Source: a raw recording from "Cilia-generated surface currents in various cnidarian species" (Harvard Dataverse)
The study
The authors filmed live cnidarians of many groups (corals, anemones, octocorals, hydrozoans, jellyfish and others) after applying a concentrated suspension of fluorescent beads, to trace any water movement along the body surface. There are usually three specimens or colonies per species; no treatments or controls are recorded.

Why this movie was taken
It is one recording of this survey, Carybdea marsupialis (a box jellyfish) specimen #1, probably the polyp stage (inferred, not recorded). Beads are 1-5 µm, applied at an unrecorded time. It is a single-view magnified colour video under red fluorescence lighting. Beads appear as bright dots, clumps or clouds, and as discs when out of focus. Tissue and background tints depend on the lighting; no tissue stain is recorded and cilia are not labelled. The animal's orientation is unknown, no structures are labelled, and other objects may be in view. The round black border is the edge of the optics. Excerpt: 300 frames, 0.0667 s apart, 0 to 20 s of a 52 s video; one frame in 2 kept, shrunk 1.50x, dark margins cropped. Scale about 1 µm/pixel (inferred; unclear whether before or after shrinking). Sinking, leftover flow, animal movement, mucus, and camera or focus shifts can also affect bead positions or appearance.

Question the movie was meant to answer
Do beads near the animal's surface move, and if so where, in what direction and how fast?

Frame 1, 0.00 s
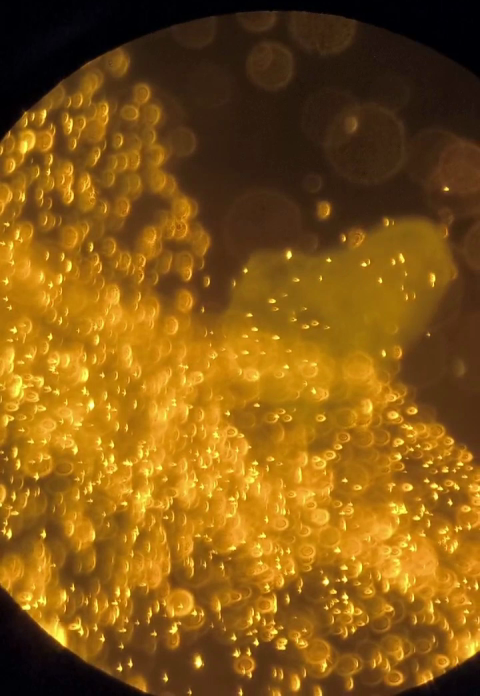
The subject is a box jellyfish, probably a polyp: a two-layered animal with an outer epidermis, thin mesoglea and a gastrodermis lining the gut. In known cubozoan polyps, a ring of tentacles armed with stinging cells surrounds a mouth borne on a contractile cone. Cnidarian epithelial cells commonly carry single cilia. Where these beat in coordination they can drive water or mucus along the surface, renewing oxygen, clearing particles or carrying food toward the mouth; muscular bending can also stir the water. The beads test which of these, if any, happens here, since steady, directed transport hugging the epidermis would favour cilia, whereas sinking or leftover flow should carry beads regardless of the surface.

At the start, a smooth, blunt lobe of tissue, probably part of the polyp's body or mouth region, projects from a dense bead suspension into sparsely seeded water. Scattered sharp beads overlie the lobe or lie along its margin, so its surroundings can be traced, although one view cannot tell attached beads from those suspended above it. The crowded beads hide the rest of the animal, and no tentacles or mouth can be identified. The uneven cloud probably reflects how the beads were applied; a single frame cannot show whether the epidermis is moving water.

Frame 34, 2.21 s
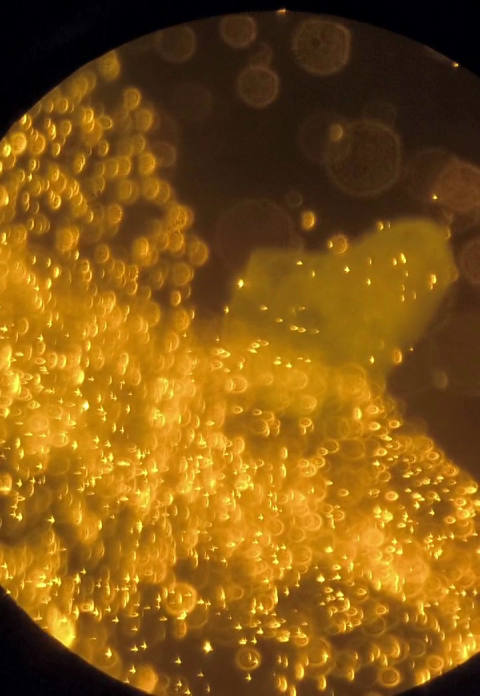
Water or mucus is probably being drawn over this lobe toward one place, the foot of its exposed flank where it meets the bead cloud. One sharp bead slides along the margin at about 30 µm/s, sits still at the shoulder for half a second, then darts round it at 50-60 µm/s and heads down the flank (nominal scale; true speeds could be half as large again). Several beads over the flank run the same way at about 20-25 µm/s and mid-lobe beads at about 5-13, and their paths bend toward the same spot. The lobe's outline barely changes, so bending does not explain this transport. The pause and dart suggest that the bead briefly touched sticky epidermis or mucus.

The epidermis does not carry all its beads: several near the tip stay in place, and are probably stuck or held in mucus. Beads in the open water also drift toward the base, mostly at 3-11 µm/s, while beads at the far side of the cloud move the opposite way, back toward the animal, at about 5. A rigid camera shift therefore cannot account for the pattern. Fast movement beside the tissue with a shared target fits ciliary pumping, but a leftover eddy, with beads at different depths, remains possible.

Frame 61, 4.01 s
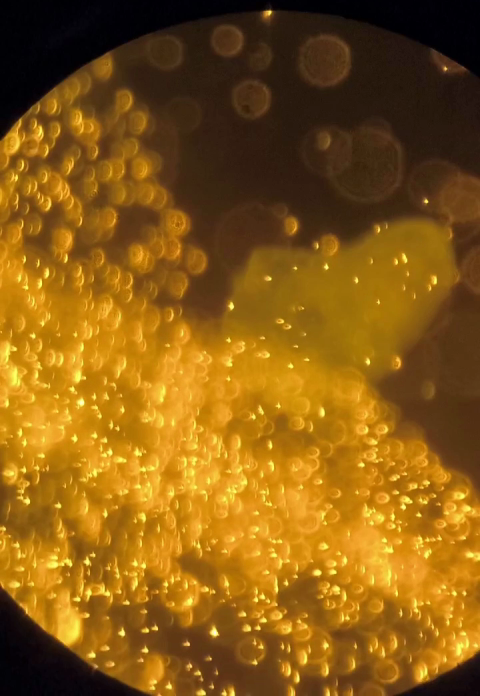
The same convergent stream persists, so this is sustained transport toward the foot of the flank. The bead tracked earlier now descends the side of the lobe at about 14 µm/s, roughly half its earlier average, but other beads over the flank still run at 17-23 and mid-lobe beads at about 7-12. One of the beads that sat near the tip comes loose and slides toward the base at about 14 µm/s, while its neighbours hold their places. That bead was therefore held only temporarily, probably by mucus or weak adhesion. The polyp itself barely moves, so muscular bending still cannot account for the flow.

Much of the surrounding water moves too. Open-water beads, including strongly defocused ones at other depths, drift toward the base or cloud at about 2-10 µm/s, and beads at the far edge of the cloud move the opposite way, back into it, at about 6. Past the foot of the flank, beads leave the tissue as a stream into the cloud at about 10 µm/s. Such a circulation could be drawn by cilia, and the beads beside the flank remain two to three times faster than those in open water. Leftover flow is still possible because the beads' height above the epidermis is unknown.

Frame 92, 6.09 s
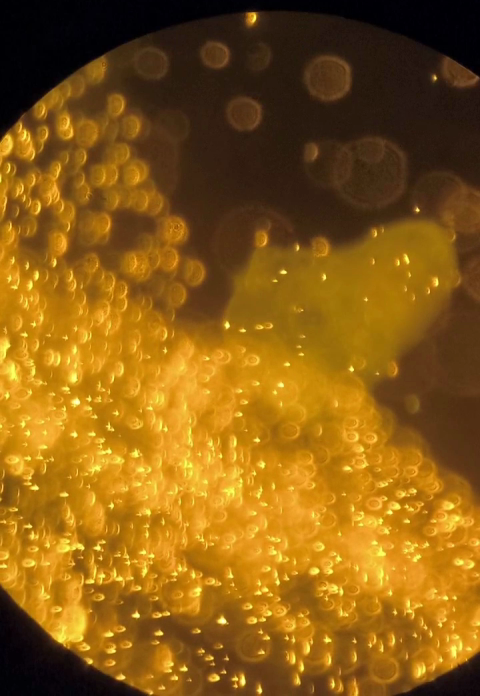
Beads reach the foot of the polyp's flank from two opposite sides, so the flow converges there and is not a one-way stream toward the base. A sharp bead over the flank runs down at a fairly steady 28 µm/s, overtaking the bead at the side margin, which has slowed to about 9; another follows it at about 21. From the base side, sharp beads come the other way, out of the cloud over the lobe's lower part, at about 16-25 µm/s. All head for the same foot of the flank, from which beads move off into the cloud at about 10 µm/s. The outline stays still, again excluding bending.

Open-water beads drift at about 3-10 µm/s and the cloud's edge across the gap at 2-6, so transport is fastest over the tissue. Opposed surface paths meeting at one place are hard to get from a simple leftover current, and favour local driving, probably by epidermal cilia. A defocused bead nears the shoulder at about 16 µm/s, while its marginal neighbour creeps and the tip beads hold their places, so slower or stuck beads lie beside mobile ones. Beads at the cloud's far edge still move back toward it at roughly 5 µm/s.

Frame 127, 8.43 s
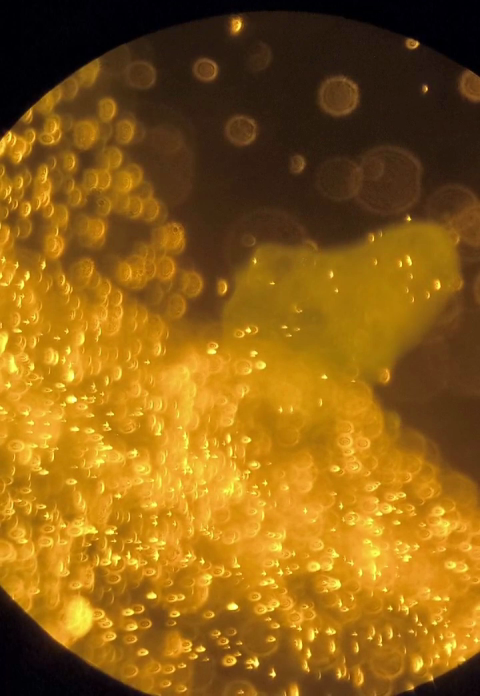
Flow past the polyp again speeds up where it rounds the shoulder of the lobe. The defocused bead approaching there accelerates from about 23 to 36-40 µm/s, then slows to 15-20 as it enters the gap beside the flank. It roughly repeats the first tracked bead's course, and a sharper marginal bead follows at about 19. Over the flank itself a sharp bead averages 29 µm/s, peaking near 38, while another from the base side runs in at about 25 toward the same foot of the flank. The repeated fast zone and the convergence look like standing features of the flow. Epidermal cilia could drive both, although water squeezing around a stationary corner would also accelerate.

The outline and the beads near the tip hold nearly still, and marginal beads near the tip creep at only 2-5 µm/s, perhaps in mucus. A sharp bead that had been crossing the middle of the lobe stops just after 6 s and stays put, as if caught on the surface.

Several of the largest, most defocused discs now move sideways toward the tip side at about 7 µm/s, while sharper open-water beads go baseward. Opposing layers imply a three-dimensional circulation, whether ciliary or leftover.

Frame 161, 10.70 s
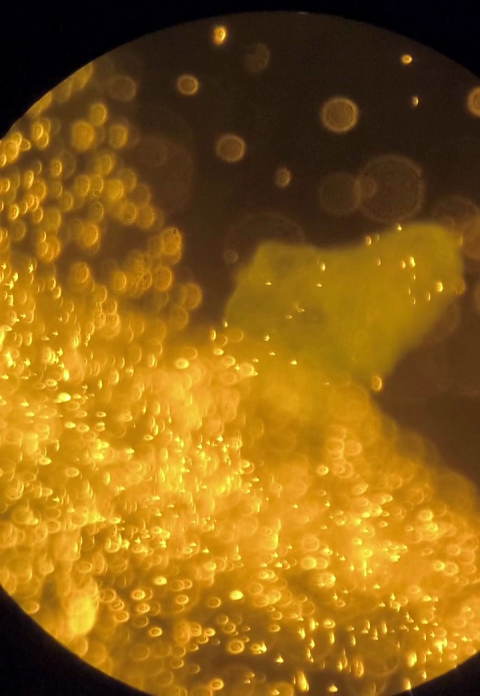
Water keeps running down the polyp's flank in a narrow fast stream and leaves the tissue at the flank's foot. The sharp marginal bead passes the shoulder and descends at roughly 25-40 µm/s, closing on the defocused bead ahead. That bead goes from about 20 to 30 µm/s in the gap, then slows to about 15 as it reaches the foot. Beads already past the foot move out into the cloud, away from the lobe, at about 10-15 µm/s, so the converging water is carried off as a directed outflow.

A steep contrast in speed stands out. Just across the gap, clustered beads at the cloud's edge shift only about 2-5 µm/s, while open-water beads keep to about 6-10. Fastest transport next to the epidermis is what ciliary driving would predict. However, the slow cluster is defocused, so it may lie at another depth, and a residual stream deflected by the polyp could look similar.

The mid-lobe bead that had stopped moves off again at about 9.5 s, at some 14 µm/s, so its capture was temporary. The lobe shifts about 3 µm tipward, carrying its tip beads with it; this supports their being stuck and leaves no sign of muscular pumping. The sideways drift of the largest discs does not clearly continue, weakening the inference of opposing layers.

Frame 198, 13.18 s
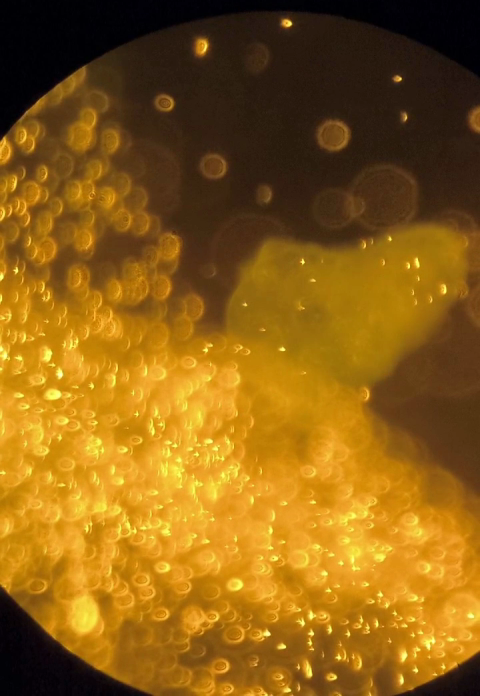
The fast stream over the polyp's flank continues, and it seems confined to beads close to the tissue. A sharp bead that had rested on the flank breaks away at about 11.2 s and slides to the foot in under 2 s, averaging about 16 µm/s with bursts near 30. By contrast, a defocused bead beside the shoulder, probably at another depth, passes at only about 11, much like open-water beads at 5-11. A base-side bead moves in at about 12. A thin layer driven by cilia over the epidermis would fit this contrast better than a broad leftover current.

The surface also catches beads. The mid-lobe bead that moved off at about 9.5 s travels about 20 µm toward the shoulder, then stops again at about 12.3 s. Catching one bead while losing another suggests weak adhesion or patchy mucus.

The cloud-edge cluster still creeps at about 2-4 µm/s, so neighbouring water remains strongly sheared. The largest discs now also drift slowly baseward, giving no support for opposing layers.

The lobe shifts roughly 4-5 µm tipward, against the flow, and most tip beads ride with it, as attached beads should. Slight muscular extension or passive sway could cause this, but it is too small and in the wrong direction to drive the beads. Two or three beads on the margin near the tip creep baseward relative to the tissue, perhaps dragged in mucus.

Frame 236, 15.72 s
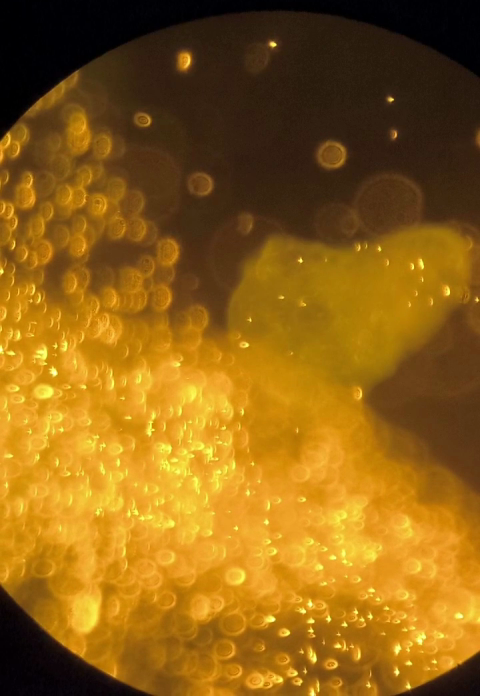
The polyp's surface holds some beads while carrying others toward the foot of the flank, as expected if water or mucus moves over patchily sticky epidermis. Two sharp beads over the middle of the lobe stay within a few micrometres of their positions, one of them the bead that stopped at about 12.3 s. Another, near the base-side flank, slides about 15 µm and then stops within the first second, perhaps caught in mucus or on the tissue. A neighbour continues at about 10-19 µm/s. That neighbour came loose from the tip group early on and has since been crossing the lobe in fits and starts, so the same bead can be held and carried in turn.

Water nearing the shoulder again moves faster than its surroundings: a defocused bead there travels at about 14 µm/s, against a typical 8 in open water and 2-5 at the cloud's edge. This bead is out of focus and still approaching the shoulder, so it does not test the faster layer against the flank.

The lobe and its tip beads shift another 4 µm or so tipward, while a few margin beads creep baseward at about 2-6 µm/s. Bending still cannot drive this flow.

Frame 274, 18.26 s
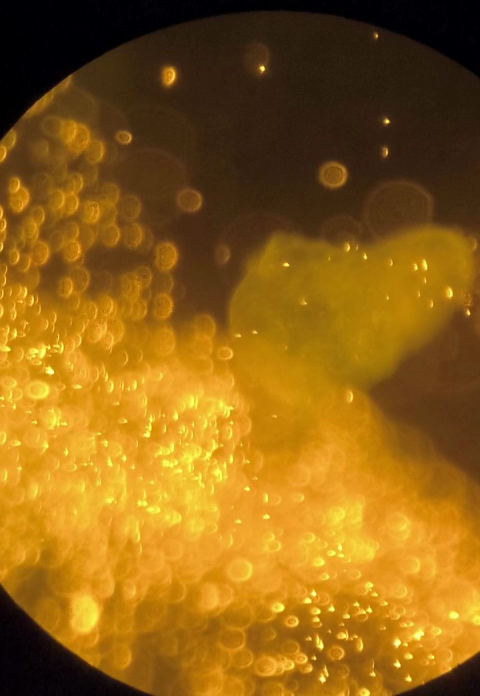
Several beads on the lobe's flank come unstuck and join the flow toward the foot of the flank, so the polyp's surface holds particles only temporarily. Two sharp beads stay nearly still until about 17 s, and a third, which had been creeping, speeds up at about the same moment; all three are sliding within about half a second. One goes at about 10-15 µm/s, the one at the side of the flank at about 15-20, and the former creeper darts at about 35 before settling near 18. A neighbour never moves.

Such stick-and-release fits beads touching mucus or sticky epidermis, perhaps a mucus strand giving way. Open-water beads keep to 6-10 µm/s throughout, so no general surge freed them. The freed beads outrun the open water and head for the same foot of the flank as earlier beads, which again points to driving close to the tissue, probably by cilia, although no cilia are seen.

The defocused shoulder bead holds about 15 µm/s, while the cloud's edge creeps at 2-6. Near-tip margin beads creep baseward at about 4-7 as the lobe itself shifts slightly tipward. The largest discs again drift tipward, at about 4, reviving possible opposing layers.

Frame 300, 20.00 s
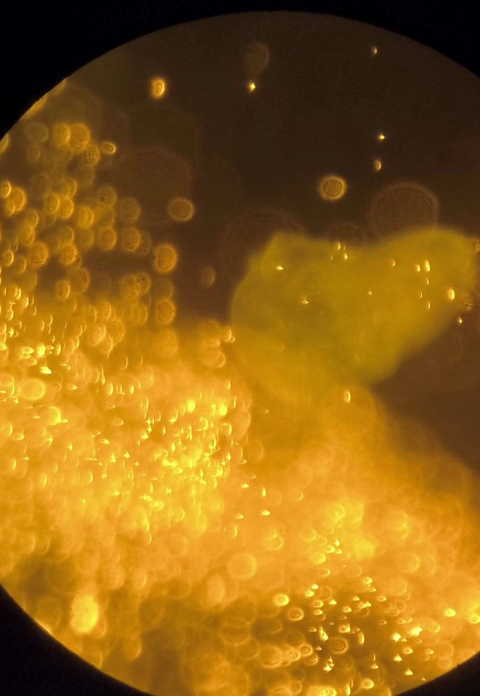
The flow toward the polyp is not fading in the open water, where beads still drift at about 4-9 µm/s, much as at 4 s. The outflow beyond the foot of the flank has weakened, from about 10 to 6 µm/s, although fewer beads now mark it. Viscosity would normally stop millimetre-scale eddies within a second or so, so something is probably sustaining this circulation: epidermal cilia, dish-wide flow, heating, or slow sinking of the dense suspension.

Two of the recently released beads slide side by side to the foot of the flank at about 13 µm/s, and the defocused shoulder bead passes at about 15, both faster than the open water. The third released bead halts on the lobe for about a second, then moves off again at about 19.3 s, another stop and start on a sticky surface. Another mid-lobe bead and most tip beads stay with the lobe, which shifts only a few micrometres tipward. Three margin beads creep baseward at about 5-12 µm/s.

Beads at the cloud's far edge again move back into it at about 5 µm/s, while the cloud edge across the gap shifts only about 1-5. This supports a wide circulation past a patchily sticky polyp, with the fastest free transport still over its flank; ciliary driving is likely but not shown directly.

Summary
Water streams over this lobe of a box jellyfish, probably a polyp, and converges on one place, the foot of its exposed flank. Beads arrive there from the free end by way of the shoulder, across the middle of the lobe, and from the base side in the opposite direction (clearest at 4.0-8.4 s). They then leave the tissue as a stream into the bead cloud. Free beads beside the flank reach 25-40 µm/s and one darts round the shoulder at 50-60 (1.7-2.1 s), while open-water beads keep to about 3-11 µm/s and the cloud's edge across the gap creeps at 2-5.

The surface is patchily sticky. Most tip beads stay with the tissue, but other beads stop and start again throughout, most clearly at 11.2 s and about 17 s. The upper lobe leans slowly: by 20 s its tip and shoulder have moved about 25 µm toward the tip side while a bead nearer the base has hardly moved. That is too slow to drive the fast beads.

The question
Largely answered. Beads near the surface do move, toward the foot of the flank from several sides and then away from the animal. Over the flank they typically travel at 10-30 µm/s, with brief peaks of 35-60; mid-lobe beads go at 5-20 and marginal beads near the tip creep at 2-12. These values use the nominal scale and could be half as large again. Many tip beads are carried only by the tissue.

The polyp's own cilia are the likeliest driver, because free beads are fastest next to the tissue, converge from opposed directions and persist for 20 s. The two other specimens of this species in the survey also show their fastest flow beside the tissue, falling about threefold with distance; in the one seen whole, it runs along both sides toward the tentacle-bearing end. In a reef coral, near-surface vortices disappeared when the cilia were arrested (PMC7200650). Here there is no animal-free or cilia-arrested control, cilia are not seen and bead height is unknown, so sinking, convection or dish-wide flow may add to the circulation.

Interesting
1. Surface flow converges and leaves as one stream. This could bring particles to a collecting or shedding site; in black corals, ciliary flow carries particles toward the mouth (PMC13319206). Whether this site is near the mouth is a guess, since no mouth is visible. The convergence is fairly certain, its function is not. Test by filming the same polyp with the mouth in view, then arresting the cilia.

2. The epidermis catches and releases particles. One bead leaves the tip group between 2.2 and 4.0 s and crosses the lobe in fits and starts, reaching the flank's foot by about 18 s; another stops at about 6, 12.3 and 18.4 s and moves on each time. Mucus strands or weak adhesion could allow both capture and cleaning. Fairly sure of the stops, not of the cause. Test with mucus staining and high-magnification tracking.

3. Water or beads may also move through depth. Several open-water discs sharpen steadily from 4.0 to 20.0 s while much of the cloud blurs and tip beads stay fairly sharp, so refocusing alone is unlikely. Sinking beads or vertical flow could explain it, and density-driven flow might contribute to the wide circulation. Moderately sure. Test with neutrally buoyant beads, depth-resolved tracking and an animal-free dish.

